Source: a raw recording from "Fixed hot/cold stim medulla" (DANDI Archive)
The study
The authors use two-photon calcium imaging in live larval zebrafish while the water flowing past is warmed and cooled, to ask how medulla neurons represent hot and cold.

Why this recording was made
It is one of many. Optical planes were recorded one after another, each during its own run of the same roughly 18 min sequence. This is plane index 16 of fish 89 (7 days old, nac -/-; Elavl3-H2B:GCaMP6s), aimed at the medulla; neighbouring regions may be included. The single grey panel shows H2B:GCaMP6s in neuronal nuclei: each small spot is a nucleus, brighter when its neuron is active. Approximate temperatures: start 24.6 °C; 18.1 at 76 s; 25.6 at 103 s; 31.2 at 159 s; about 34 at 212-222 s; near 32.3 at 249-316 s; near 17.8 at 412-496 s; near 25.2 at 542-625 s; near 32.1 at 665-739 s; near 17.7 at 919-970 s; near 29.5 at 1004-1018 s; 24.9 at 1049 s; 30.8 at 1068 s. The 171 frames each average 15 raw frames (6.3 s), hiding faster changes. Pixels are 0.893 µm. Smoothed, fixed contrast; motion and bleaching uncorrected; focus may drift; orientation may be rotated or mirrored. It was not chosen for its content and may be uneventful.

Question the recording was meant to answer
Does nuclear fluorescence in this plane change with water temperature, and if so, where and when?

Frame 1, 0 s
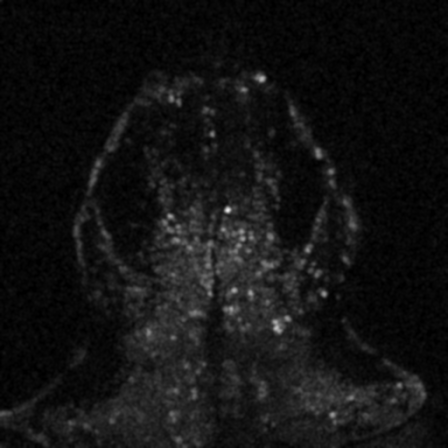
Larval zebrafish sense water temperature largely through trigeminal neurons in the head and somatosensory neurons along the body. In earlier work, trigeminal input reached the hindbrain, where circuits transform temperature level and rate of change into signals that adjust swimming. The experiment will warm and cool the water repeatedly, to ask which medullary neurons respond to heat, cold or change, and whether they adapt.

Here, the brain's neurons form a dense, roughly bilateral field around a dark midline, narrow at one end and broad at the other. Which end is rostral is not certain from this plane. The dark spaces on either side hold few labelled nuclei and could be the ears or another nucleus-poor compartment. The thin outer contours are themselves lined with labelled nuclei, and a fainter line lies outside them, so they are probably not the skin surface and cannot be dismissed as non-neuronal. H2B:GCaMP6s reports calcium inside nuclei, which rises and decays more slowly than spiking, so each 6.3 s average shows sustained rather than momentary activity.

At 24.6 °C, most nuclei are dim, while a scattered minority are bright, including one close to the midline and a tight cluster on one side, toward the broad end. These neurons may be tonically active, but high indicator expression or better focus could look the same. No temperature response can be judged yet; this frame is the baseline. Responses that repeat with each heating or cooling would argue for tuning, whereas uniform shifts could reflect GCaMP's own temperature dependence or tissue movement.

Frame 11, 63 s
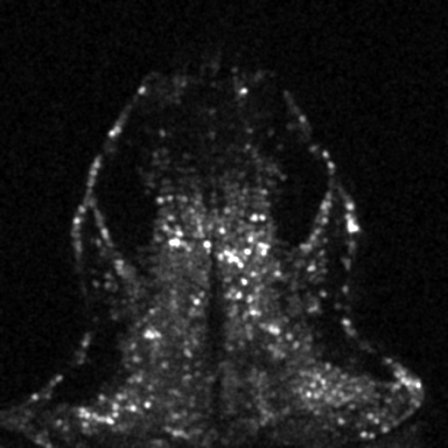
As the water cools toward its 18.1 °C low at 76 s, a subset of medullary neurons appears to be recruited. From about 31 s, scattered nuclei brighten in place, slowly at first and then sharply between 50 and 63 s. The strongest group lies beside the midline at mid-length and is denser on one side, while many neighbouring nuclei stay dim. That selectivity fits cold- or cooling-driven input, probably relayed from trigeminal and somatosensory neurons, with slow nuclear calcium accumulation delaying the peak. A level response and a rate response cannot yet be separated.

Nuclei in the outer contours and in the tissue flanking the brain's broad end brighten too. They could be responding cells, but sharper focus or GCaMP's temperature dependence may contribute, and a tilted plane could produce the asymmetry. Because the pattern of nuclei changed between 0 and 13 s, suggesting a focus shift, the first frame is a poor baseline; 13–31 s is better. Fading during rewarming, then return in later cold periods, would support true cold tuning.

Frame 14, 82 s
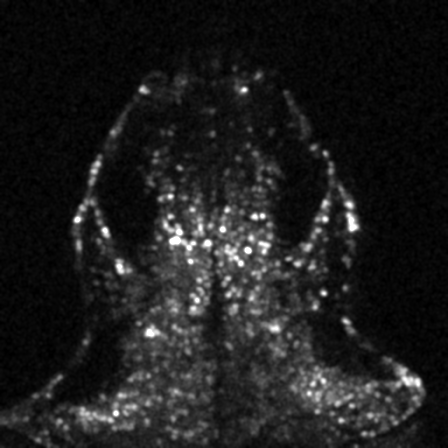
Around the 18.1 °C low at 76 s, the medulla appears to show its broadest activity so far, but tissue movement now mixes with any neural response. Up to 75 s, nuclei flanking the midline brighten mostly in place, and more become visible on the side that had been sparser; the brightest nuclei are then about three and a half times their level in mild water. This fits cold input continuing to build nuclear calcium, though gradual refocusing could contribute.

By 82 s, with rewarming just begun, part of the bright paramedian cluster dims while a column of nuclei across the midline stays visible and more nuclei toward the brain's narrow end stand out. Falling cold drive could dim some cells, but the outer contours and the flanking tissue at the broad end change pattern over the same step, so the optical plane probably shifted through the brain, perhaps because the fish moved or the preparation deformed thermally. The one-sided bias noted at 63 s therefore looks at least partly like plane tilt. Several bright nuclei persist, consistent with slow calcium decay or high indicator expression; continued rewarming should help separate these.

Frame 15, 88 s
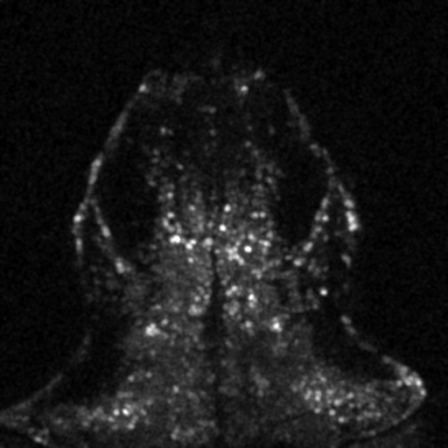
As the water rewarms, probably to about 21 °C by interpolation, fluorescence falls across much of the hindbrain. Falling cold drive could contribute, but the drop cannot be read as neurons simply switching off. The column of nuclei beside the midline that stood out at 82 s fades, and many nuclei toward the brain's narrow end dim. Nuclei in the outer contours dim as well, and the flanking tissue at the broad end changes its pattern of spots again, so the optical plane is probably still moving through the tissue. A direct thermal effect on GCaMP could add to a general dimming.

The loss is uneven. Several bright nuclei on both sides of the midline persist, while across the midline from the fading column a small spot farther from the midline brightens. These differences could reflect neurons with slower calcium decay or warming-related drive, but depth change could also bring different nuclei into view. Cold tuning therefore remains plausible but untested until the longer cold period.

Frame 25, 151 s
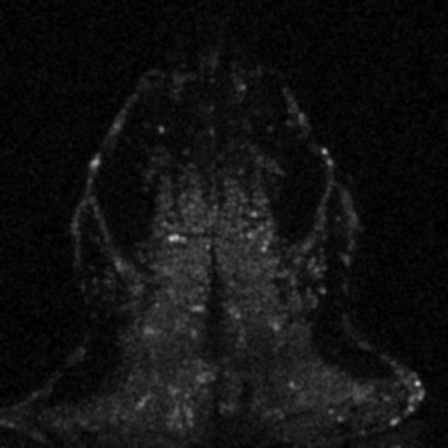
As the water rewarms from the cold low to 25.6 °C at 103 s, the broad medullary activity collapses. Most bright nuclei flanking the midline fade between 88 and 101 s, before the water is fully back to its starting temperature. Losing cold drive would predict this fading, with nuclear calcium clearing over seconds. However, the outer contours and the flanking tissue at the broad end dim too and their spot patterns change, while the image slides by about 3 µm, so a depth shift probably exaggerates the drop.

A few nuclei remain distinct, including a lateral pair and one beside the midline. The pair, and a nucleus across the midline, look brighter from about 119 to 138 s, then dim by 151 s. The water was not warming when they brightened: it eased from 25.6 °C down to 23.8 °C by 134 s, and they faded as it climbed toward 29 °C. These nuclei are therefore better candidates for neurons driven by mild cooling, or by lost warmth, than for adapting warmth neurons, although the tissue slid back over the same seconds and focus could mimic the change. No broad heat-activated population has appeared; hotter water should test for one.

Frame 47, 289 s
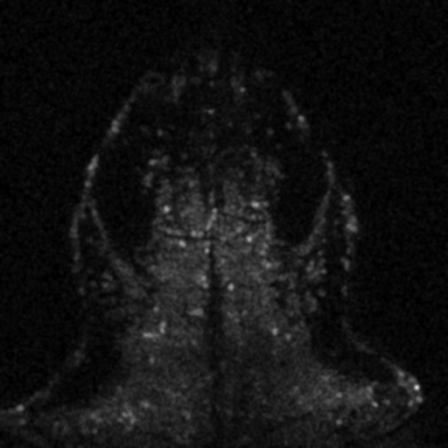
A broad set of medullary neurons appears briefly active near the hottest water, about 34 °C at 212–222 s, and that brightness is lost almost as soon as the water begins to ease back. Most nuclei change little through 207 s, then many brighten on both sides of the midline at 214–226 s. They have mostly faded by 232 s, while the water is still above 33 °C, and are quiet by 264 s. The response is small, the brightest nuclei rising about 30% over their level at 151 s, against several-fold in the cold. Near-noxious heat, relayed by trigeminal and somatosensory neurons, could drive this; the decline could mean a high threshold, sensitivity to warming, or adaptation.

The outer contours do not brighten, which argues against a general gain in signal. However, internal tissue landmarks change most at 226 s and then return, so depth shift, perhaps from struggling, remains a serious alternative. A small paramedian cluster behaves differently: it is already brighter by 163 s near 31 °C, stays so while the water dips to 28.5 °C at 193 s, is visible through 245 s and has faded by 264 s at a steady 32.3 °C. It may signal warmth with slow adaptation, but the plane moved too. Its neighbour across the midline persists into 289 s.

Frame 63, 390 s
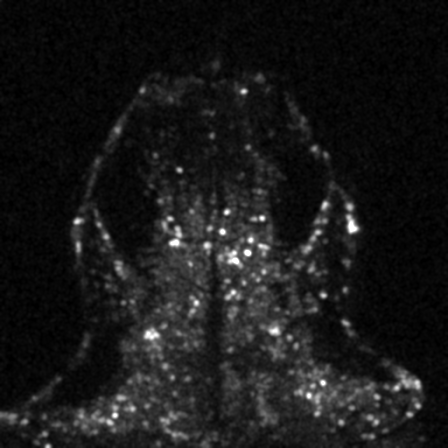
As the water cools from about 32 °C, medullary neurons are recruited again, the first repeat of the brightening seen during the initial cooling. The step is gradual, then steep. Nuclei stay mostly dim to 320 s; a lateral group on each side of the brain and a row near the midline at mid-length stand out by 358 s, more join by 371 s, and many are bright by 390 s, unevenly across the midline.

The early recruits matter most, because the internal tissue landmarks hold nearly steady through 371 s. The lateral groups are already rising by 352 s, when the water is still near 27 °C, so these neurons may signal cooling, or loss of warmth, rather than absolute cold. Slow nuclear calcium would build this into a ramp.

The surge by 390 s is less secure: landmarks fade and the outer contours and flanking tissue at the broad end brighten too, so refocusing or GCaMP's temperature dependence may add. Whether the activity outlasts cooling at a steady 17.8 °C should separate level from rate responses.

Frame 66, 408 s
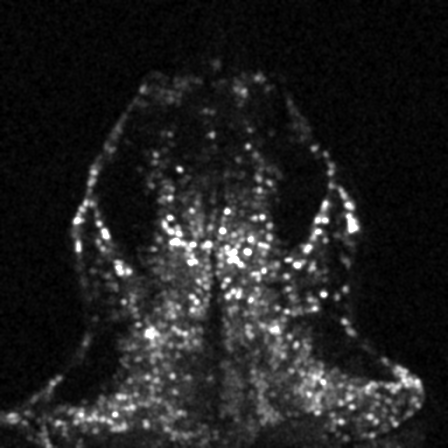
Medullary recruitment spreads as the water nears 17.8 °C, still cooling by interpolation. Nuclei already bright at 390 s mostly stay bright in place, and others join: a pair beside the midline on the previously sparser side strengthens by 396–402 s, then a column of small nuclei along that midline edge emerges by 408 s, alongside more nuclei toward the brain's narrow end. The paired lateral groups, among the earliest recruits, gain only modestly, though display saturation could hide further increases. This order fits neurons with different cold thresholds, or continued nuclear calcium build-up, and makes the response more bilateral.

The gain is not confined to the brain's core. Nuclei in the outer contours and in the flanking tissue at the broad end brighten together with it, and the diffuse glow rises. Those cells may also respond, but cold-dependent GCaMP brightness or a gradual depth shift could contribute, and could itself reveal the midline column. The resemblance to 63–75 s strengthens the case for repeatable cold-associated change, but the same artefacts could repeat too. The coming steady cold is the test: rate-driven neurons should fade, level-driven ones persist.

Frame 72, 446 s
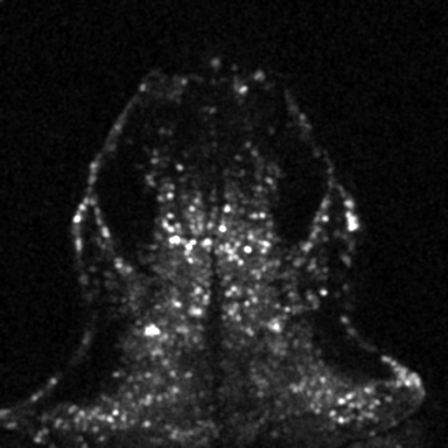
Many medullary neurons lose signal once the water settles near 17.8 °C, while a subset holds on. Activity is broadest around 415–421 s, then wanes from about 427 s, most toward the brain's broad end and among small nuclei beside the midline. One part of the midline column outlasts its neighbours, strengthening until 427–433 s before fading by 446 s. The early-recruited lateral groups differ: one stays bright throughout, the other weakens but remains distinct. Some mid-length paramedian nuclei persist too.

Fading during constant cold would fit rate-sensitive or adapting neurons, their nuclear calcium clearing slowly. The persistent cells could be cold-level neurons, so a pure cooling-rate signal now looks less likely for the lateral groups, although slow decay or high expression is possible.

With water temperature steady, GCaMP's temperature dependence explains this fading poorly. Depth drift remains an alternative, because nuclei in the outer contours dim and the flanking tissue at the broad end changes its spot pattern as the neurons fade, although those cells may themselves be adapting.

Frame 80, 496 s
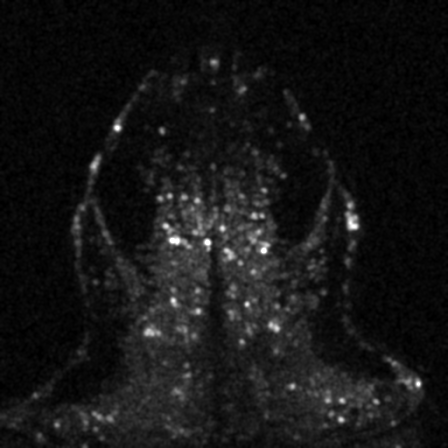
Medullary activity keeps shrinking during steady cold near 17.8 °C, settling into a smaller set of active neurons. Most of the loss comes between 452 and about 471 s, when nuclei beside the midline and toward the brain's broad end dim; later changes are smaller. Because the water is no longer cooling, this fits adaptation or loss of a cooling-rate signal, with nuclear calcium lagging behind. The dimmest brain tissue, which had doubled by 415 s, is back to within about 15% of its mild-water level although the water is just as cold, so GCaMP's direct temperature dependence can explain only a small part of the earlier rise.

Several neurons at mid-length, including one at the midline, stay bright to 496 s. Both lateral groups remain distinct, but the one I described as staying bright throughout now weakens too, so it looks partly adapting rather than a pure cold-level signal. Residual calcium from cooling is a poor explanation for signal lasting over 80 s; sustained cold drive or high expression is likelier.

Depth drift still matters: some contour nuclei emerge while others fade, the flanking tissue at the broad end loses many spots, and a few brain nuclei become clearer against the decline. Rewarming should test whether the remaining neurons depend on cold.

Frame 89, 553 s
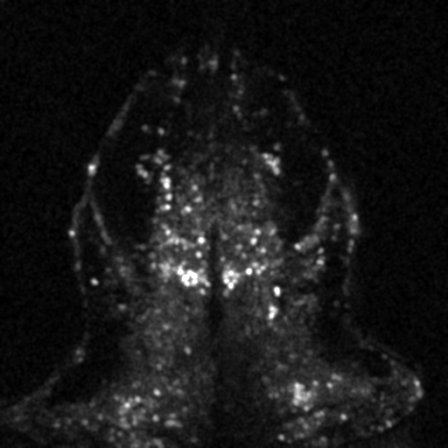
Rewarming removes most of the signal that had persisted in the cold, as expected if these medullary neurons depend on cold drive. The bright mid-length nuclei, including the one at the midline, and both lateral groups hold to 503 s, weaken by 515 s while the water is still cool by interpolation, and are faint by 534–540 s. High expression alone now explains them poorly. The outer contours dim too, and the plane shifts briefly at 528 s, so movement may exaggerate the loss.

With the water newly settled near 25.4 °C, a different set of nuclei then fires. At 547 s the nuclei are smeared along one axis, as happens when the fish moves during the scan, and bands on both sides of the midline already glow; by 553 s the image is sharp again and dense clusters flanking the midline, groups bordering the dark lateral spaces and flanking cells at the broad end are bright, the brightest nuclei at about two and a half times baseline. Movement at the onset makes activity around a struggle or swim, probably set off by rewarming, the likeliest reading. In another plane of this fish, recorded in its own run, a smeared burst came at the same point of the sequence. Internal landmarks and contour patterns change together, so a depth shift may also have exposed different cells.

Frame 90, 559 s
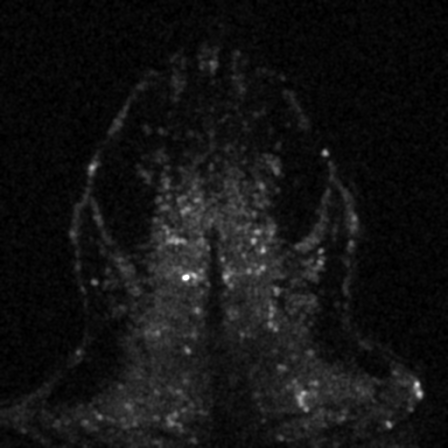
The near-symmetric burst of medullary signal collapses within one 6.3 s average while the water stays near 25.2 °C, so it was not sustained coding of this temperature. The dense clusters flanking the midline and the groups bordering the dark lateral spaces lose most of their extra brightness, though several still mark the same sites faintly. A brief volley around the movement that began at 547 s would end this way, with nuclear calcium clearing in place, although nuclear GCaMP6s usually clears over seconds, so the fall is steep for decay alone.

A depth shift therefore probably contributes: many contour nuclei dim too, and on one side of the brain two bright lateral spots give way to a fainter column of different shape. The plane has not changed completely, because nuclei on both sides of the midline keep their positions. One member of a paramedian cluster stays bright while its neighbours fade, perhaps through prolonged firing or because it remains in focus. The delayed-warming reading from 553 s is now weaker as a sustained signal, but a movement triggered by rewarming is not excluded.

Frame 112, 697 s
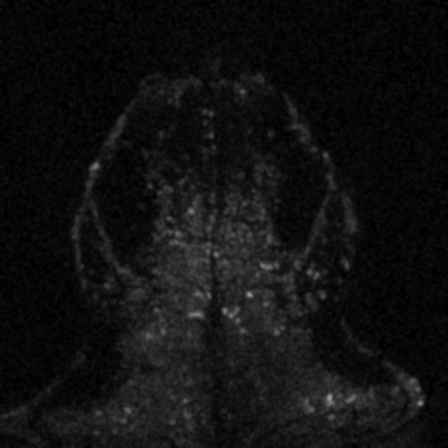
Warming to about 32 °C leaves a sparse set of medullary neurons bright, without the broad recruitment seen near 34 °C; overall, fluorescence settles some 15% below its level at 25 °C, the opposite of a population response to heat. While the water held near 25.2 °C, the paramedian nucleus that outlasted the 553 s burst fell silent or left focus by 572 s, and the remaining pattern was fairly stable to 628 s, showing little response to a constant mild temperature.

During heating, small groups on both sides of the midline become more distinct between 628 and 672 s. They stay visible at 697 s, some slightly dimmer, as does a lateral group that emerges by 672 s. This could be heat drive persisting with partial adaptation, and the absence of wider activity fits a higher threshold in other cells.

The plane also moves between 628 and 653 s: the dark midline gap narrows, tissue at the narrow end changes shape and a midline row of nuclei appears there. The paramedian groups occupy sites already faintly marked at 25 °C, but their shapes change, so cell identity is uncertain. Heat tuning remains provisional.

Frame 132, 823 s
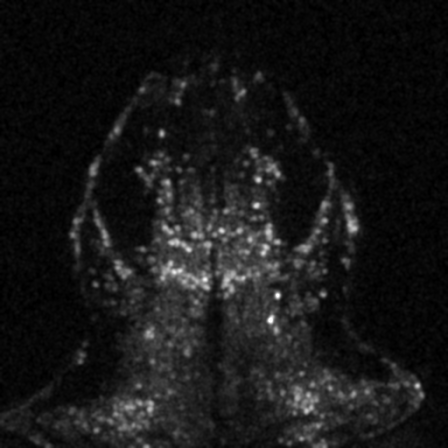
A small set of medullary neurons appears to respond as the water leaves 32 °C, before a much wider burst obscures the picture. While the water is still warm, the paramedian group on one side dims by 716–741 s, partly adapting or leaving focus; its counterpart persists to 779 s and weakens by 804 s, which fits loss of heat drive. Meanwhile, a lateral group on each side of the brain strengthens gradually from 741 to 804 s with landmarks nearly steady. These are probably the early recruits of the previous cooling, so the repeat, again before deep cold, supports a cooling or loss-of-warmth signal.

At 817 s, with the water drifting near 25 °C, the nuclei are smeared along one axis, as at 547 s, and by 823 s they form bright, near-symmetric bands across the midline and line the dark lateral spaces, at much the same sites as at 553 s. Recurrence after opposite temperature changes, each time beginning with blur, favours activity tied to a struggle or swim over thermal tuning. Nuclei in the outer contours and flanking tissue brighten too, and the paramedian nuclei vanish, so a depth shift may add; how quickly the burst reverses will matter.

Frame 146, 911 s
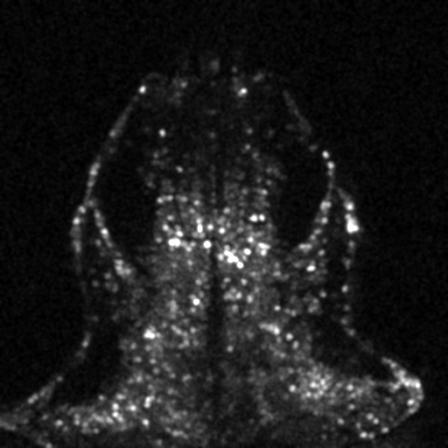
The third cooling recruits a broad set of medullary neurons, and its timing suggests a cold threshold. The 823 s bands are largely gone by 829 s and absent by 836 s, reversing as quickly as at 553 s, so movement-related activity remains likelier than thermal coding. The medulla then stays mostly quiet to 880 s while the water keeps cooling. Both lateral groups remain visible, one strengthening from 867 s. Between 880 and 898 s a nucleus at the midline, a neighbouring paramedian cluster and scattered nuclei toward the brain's broad end brighten sharply; more join by 911 s.

By interpolation the surge begins near 21–22 °C, close to the two earlier coolings, although this ramp is slower than the last. That favours absolute cold over elapsed time or cooling rate alone, with the lateral groups responding earlier.

Depth shift looks less important here, because the midline gap and several already visible nuclei hold position. Nuclei in the outer contours and flanking tissue brighten too. GCaMP's direct temperature dependence probably adds little, because dim brain tissue had fallen nearly to baseline by 496 s in equally cold water; some of these outlying cells may respond to cold themselves.

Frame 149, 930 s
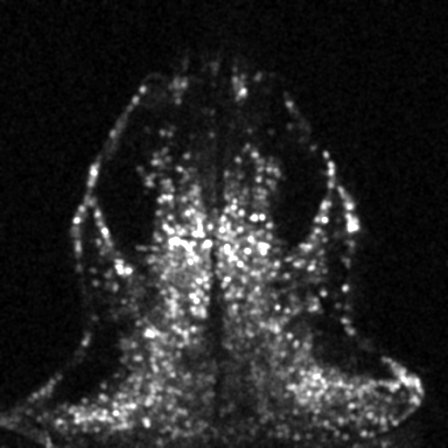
Cold input probably continues to recruit medullary neurons as the water reaches about 17.7 °C, but the last step is too abrupt and widespread to be this alone. Through 924 s, growth is modest: beside the midline, nuclei next to one already bright at 911 s strengthen one by one, while the midline nucleus and paramedian clusters stay bright. By 930 s these nuclei belong to a full column along the midline, and many others brighten across both sides, including those bordering the dark lateral spaces at the narrow end; mean brain signal jumps by about 30% in one average.

The column resembles the one that emerged late in the second cooling, fitting a colder threshold or slow nuclear calcium build-up. The 930 s step, however, comes after the water has stopped cooling, so the cooling rate cannot drive it directly. A movement-related volley is possible, though the nuclei are not smeared as they were at 547 and 817 s. Depth shift probably contributes too: a bright nucleus at the narrow end fades, contour spots change, and one lateral group becomes blurred. Several cold-recruited nuclei hold position, so displacement is probably small. Whether the new cells persist should help separate these.

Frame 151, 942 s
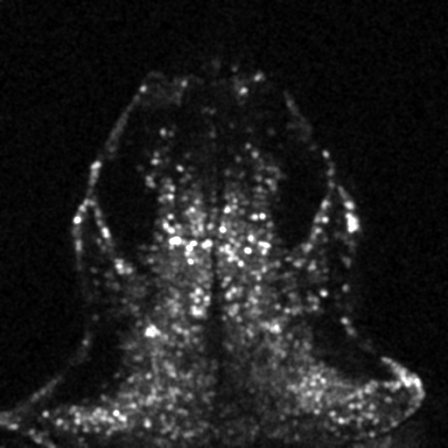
The broad recruitment at 930 s was mostly transient: many medullary neurons lose signal over the next two averages while the water stays near 17.7 °C. Nuclei at the narrow end, cells next to the mid-length clusters and much of the brain toward its broad end dim by 936 s and further by 942 s. This stepwise fading fits nuclear calcium clearing after a brief volley, perhaps movement-related or a transient response to deep cold, better than the one-step collapse at 559 s did.

A smaller population persists in place: the midline nucleus, its paramedian neighbours on both sides, a pair near one dark lateral space, and a cluster beside the midline nearer the broad end, part of the column seen at 930 s. These are the better candidates for sustained cold drive, though saturation could hide partial decay.

The lateral group that blurred at 930 s is distinct again, and some contour nuclei dim, so the plane is probably settling back and exaggerating the loss.

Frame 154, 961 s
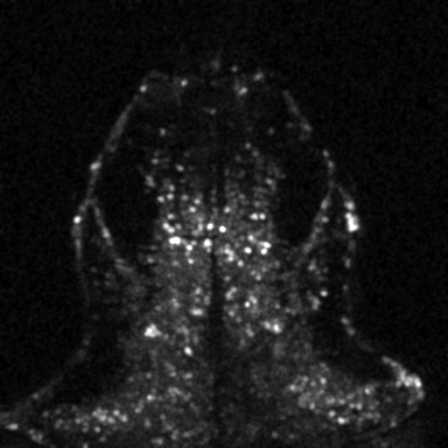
The medullary response keeps narrowing in steady cold near 17.7 °C, as it did in the second cold period. The cluster beside the midline nearer the broad end loses signal gradually through 961 s, so my 942 s suggestion that it carries sustained cold drive now looks weak; adaptation, or nuclear calcium clearing after the 930 s volley, fits better. The midline nucleus, many of its mid-length paramedian neighbours and both lateral groups remain bright in place about 30 s after that volley, making them stronger candidates for a maintained cold-level signal.

A few neurons go the other way. A nucleus beyond the fading cluster, toward the broad end, emerges at 949 s and strengthens, and one next to the midline nucleus, toward the narrow end, and another across the midline from the cluster also brighten. They may integrate cold slowly or be firing spontaneously.

The midline gap holds steady, but inner contour nuclei near the dark lateral spaces and flanking cells at the broad end dim too. A small depth drift could add to both the losses and the new spots, or these cells may adapt as the neurons do.

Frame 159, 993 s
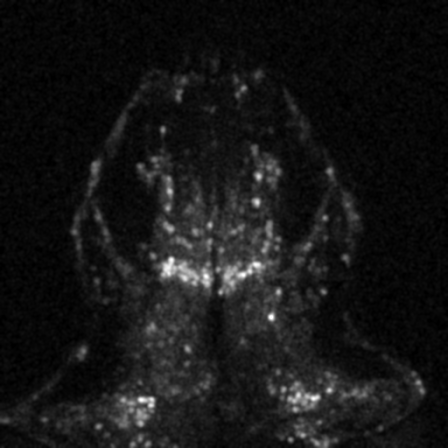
Rewarming withdraws the cold-associated activity, which fits medullary neurons that depend on cold drive. The midline nucleus, its mid-length paramedian neighbours and both lateral groups stay bright to 967 s, fade stepwise in place from 974 s, and are faint by 986 s, when the water is near 22 °C by interpolation. This repeats the loss during the previous rewarming and strengthens the maintained cold-level reading. The outer contours and flanking cells dim too, so focus may exaggerate it.

At 993 s, near 25 °C, different nuclei are suddenly bright: a dense, near-symmetric band across the midline, groups lining the dark lateral spaces, and flanking clusters at the broad end. The nuclei are smeared along one axis, so the fish probably moved, as at 547 and 817 s, and the band falls on the same sites as before. Similar temperatures passed without it, including the brief rewarming near 101 s, so movement-related activity remains likelier than tuning to 25 °C. Rewarming after a long cold spell may nevertheless provoke it: another plane of this fish, recorded in its own run, shows smeared bursts at both such rewarmings and none near 823 s. Changed contour and flanking patterns support some displacement, although a paramedian nucleus and one lateral group remain faintly in place.

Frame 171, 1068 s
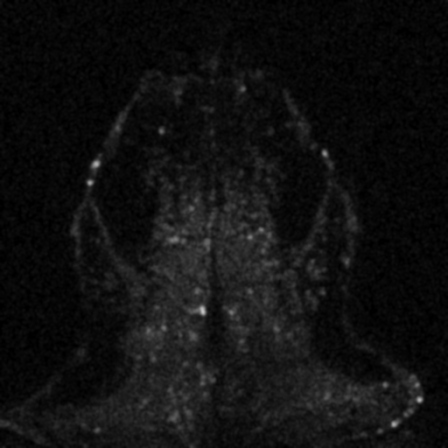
The brief drop from about 29.5 to 24.9 °C engages only a sparse, paired set of medullary neurons. The 993 s band dims in place, still faintly marking the same sites at 999 s, and is gone by 1005 s. Fading where it stood, rather than sliding out of view, fits nuclear calcium clearing after a short volley around movement, and argues against displacement alone. A lateral group on each side of the brain and small mid-length clusters sharpen by 1030 s and hold through 1055 s; the lateral groups weaken by 1068 s, during rewarming. If these are the earlier lateral recruits, their response without deep cold supports signalling of cooling or lost warmth, while the absence of broad recruitment fits a colder threshold elsewhere.

Paramedian nuclei flanking the midline emerge by 1018 s in warm water, fade only partly, and one brightens sharply by 1068 s near 30.8 °C. They probably match the earlier heat candidates. However, the midline gap narrows and contour nuclei brighten at 1068 s, partly restoring the 1018 s view, so temperature-linked movement of the plane could mimic both responses. Repeated cold recruitment remains the stronger finding; heat tuning stays provisional.

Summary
Larval zebrafish detect temperature through trigeminal and somatosensory neurons; in earlier work, trigeminal input reached hindbrain circuits that adjust swimming. Here, neurons in this medulla-targeted plane were most reliably recruited by cold. Nuclear calcium signal rose during all three deep coolings (about 50–76, 358–421 and 880–930 s), the brightest nuclei reaching about 3.5–4 times their level in mild water. A lateral group on each side of the brain led the later two, while midline and paramedian neurons joined mainly nearer 20–22 °C or below. During steady cold, many cells faded (427–471 and 936–961 s), consistent with adaptation or loss of a cooling-rate signal, but a smaller set stayed bright until rewarming dimmed it (503–540 and 967–986 s). Heat gave less: a brief, modest brightening near 34 °C (214–226 s) and sparse paramedian candidates near 31–32 °C. Three near-symmetric bursts (547–553, 817–823 and 993 s) each came with smeared nuclei and faded within one or two averages, so they probably reflect activity around movement, with some plane displacement. By 1068 s most nuclei were dim again. Focus shifts recurred throughout.

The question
The movie answers partly. Nuclear fluorescence changes with temperature, most convincingly in cold: mid-length paramedian and midline nuclei and the lateral groups brighten at 63–75, 390–421 and 898–961 s, then fade with rewarming. The 911 s frame, set against 289 and 1068 s, shows the contrast. Persistence to 496 and 967 s supports a cold-level component; earlier fading supports adaptation. GCaMP's own temperature dependence is a small part, because dim brain tissue doubled by 415 s yet was within about 15% of baseline at 496 s in equally cold water. Smaller drops to 23.8 °C (119–138 s) and 24.9 °C (1030–1055 s) engaged only a few nuclei, in the second case mainly lateral and mid-length groups. Heat tuning is unresolved, because the 34 °C peak came once, coincided with a plane change, and warm-associated paramedian nuclei changed with the plane. Depth shifts prevent reliable response sizes or cell counts.

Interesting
1. Near-symmetric bands flanking the midline, with groups lining the dark lateral spaces, brightened at 553, 823 and 993 s, each near 25 °C by measurement or interpolation and at overlapping sites. Motion blur at each onset, and fading in place after 993 s, favour motor-related populations over a different depth alone. Another plane of this fish, in its own run, burst at both rewarmings from long cold but not near 823 s, so rewarming may provoke movement. I am fairly sure of the recurrence, moderately of the cause. Tail recording with fast volumetric imaging would test this.

2. Lateral groups brightened before deep cold and midline cells later, suggesting separate channels for lost warmth and absolute cold. Confidence is moderate, since saturation and slow nuclear calcium blur the order. Cooling steps of different depth and speed, with motion correction, would test this.

3. The outer contours and flanking tissue at the brain's broad end brightened in cold alongside the brain, some contour cells about fourfold. These contours are lined with labelled nuclei and lie inside a fainter outline, so they are probably not skin and could be neurons that respond to cold. I am fairly sure of the co-variation, not of the cells' identity. Matching this plane to a brain atlas, and repeating the sequence with a calcium-insensitive nuclear marker, would distinguish response from artefact.

